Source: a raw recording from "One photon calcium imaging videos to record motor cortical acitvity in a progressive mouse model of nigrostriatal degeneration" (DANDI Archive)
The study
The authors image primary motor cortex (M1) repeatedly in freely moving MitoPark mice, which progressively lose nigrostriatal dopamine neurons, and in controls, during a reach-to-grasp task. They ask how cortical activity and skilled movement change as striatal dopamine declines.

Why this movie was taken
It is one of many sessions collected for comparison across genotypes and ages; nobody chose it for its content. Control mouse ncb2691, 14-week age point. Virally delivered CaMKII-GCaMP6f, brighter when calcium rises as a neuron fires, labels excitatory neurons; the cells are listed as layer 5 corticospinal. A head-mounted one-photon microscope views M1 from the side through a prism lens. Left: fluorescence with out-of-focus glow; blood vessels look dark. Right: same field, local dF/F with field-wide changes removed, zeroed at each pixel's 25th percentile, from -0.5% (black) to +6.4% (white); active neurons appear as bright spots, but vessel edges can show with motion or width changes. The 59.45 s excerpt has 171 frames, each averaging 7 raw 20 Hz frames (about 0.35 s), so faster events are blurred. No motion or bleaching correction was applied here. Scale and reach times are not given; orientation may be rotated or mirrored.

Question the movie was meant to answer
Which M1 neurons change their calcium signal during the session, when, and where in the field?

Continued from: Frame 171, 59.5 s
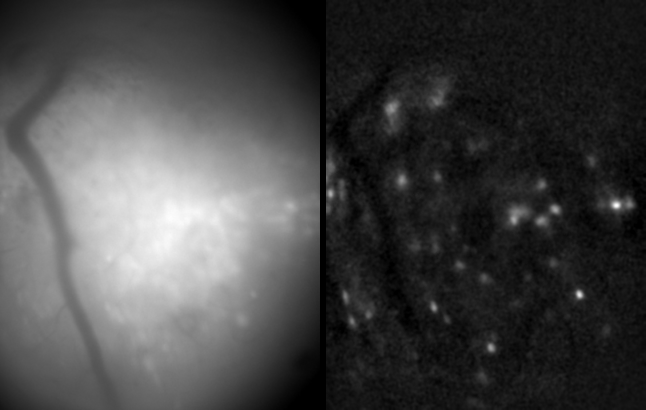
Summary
Layer 5 corticospinal neurons integrate cortical and thalamic input and send motor output to the spinal cord. Calcium enters as they fire; single-neuron GCaMP6f transients last about a second in other work [PMC6593119], and sources here decline with a time constant of about 1.4 s. In this control mouse, independent firing of single cells alternates with waves of one recurrent ensemble. A persistent cell leads the opening seconds, but the ensemble already appears at 1.8–2.8 and 5.9 s, before its longest activation at 8.7–11.9 s. Firing then narrows to two neurons (16.4–18.2 s) before near-simultaneous recruitment at 18.5–19.2 s.

Further pulses peak near 19.6, 20.6, 21.7, 23.8, 32.9, 35.0–36.0, 53.5 and 57.0 s, with weak ones at 31.8, 41.6 and 50.4 s. Between the bouts, firing passes among scattered cells, with few lit near 40.6–40.9 s. Some neurons stay bright for seconds, probably through continued firing. Shared excitation probably drives the waves, with different inputs or local inhibition setting each cell's course. At 59.5 s a new far-side group is active, with no evident lasting rise or loss of population activity.

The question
The movie answers this partly. It shows well when and where compact sources brighten: the lower cell at 0.0 s that returns at 15.7 and 17.8 s, a far-side cell at 14.7 s that is active again at 28.3 s with a partner below it, two different neighbours in the brightest tissue at 1.4–8.0 and 16.4–18.2 s, and the far-side group at 59.5 s. A lower far-side cell appears in the same place at 43.7 and 59.5 s, so individual sources can be followed. Sideways motion is small enough to explain little of the compact signals. Less certain are broad signals near the bend and sources at the field edge or vessel. Saturation hides peaks, field-wide activity is subtracted, and cell identity needs source extraction. Reach-related firing and any dopamine effect cannot be judged here.

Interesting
1. A loosely stable ensemble, comprising the central cluster, compact cell toward the vessel and lower pair, recurs in more than a dozen pulses, often one to two seconds apart within bouts separated by several seconds. The number of co-active cells varies more than chance shuffling of each cell's timing predicts; one-minute excerpts from two other control mice and from this mouse at 18 weeks did not pass the same test. The vessel tends to darken with the waves, which could mean the mouse was moving or could follow from background subtraction. I am confident of the recurrence, less of its cause. Motion-corrected traces aligned to reach video would test it.

2. Partners change while the core stays. In the lower field, a cell beside the pair's upper member follows it at 36.0–36.4 and 57.7 s, yet fires without a wave at 26.9 s and is faint in most waves. This argues against a fixed order or regular alternation; occasional extra input to that cell is more likely. Recording many waves at faster sampling would show whether any order exists.

3. Thin processes extend from active somata (16.4–18.2, 20.3, 25.5 and 26.6 s), and those measured point in nearly the same direction. That shared orientation supports apical dendrites filling with calcium during strong firing; in other cortex, layer 5 trunk and somatic calcium signals are highly correlated [PMC6974354]. Stacked cells or blur could still mimic some. Two-photon imaging of sparsely labelled cells could confirm continuity and show whether soma or dendrite leads.

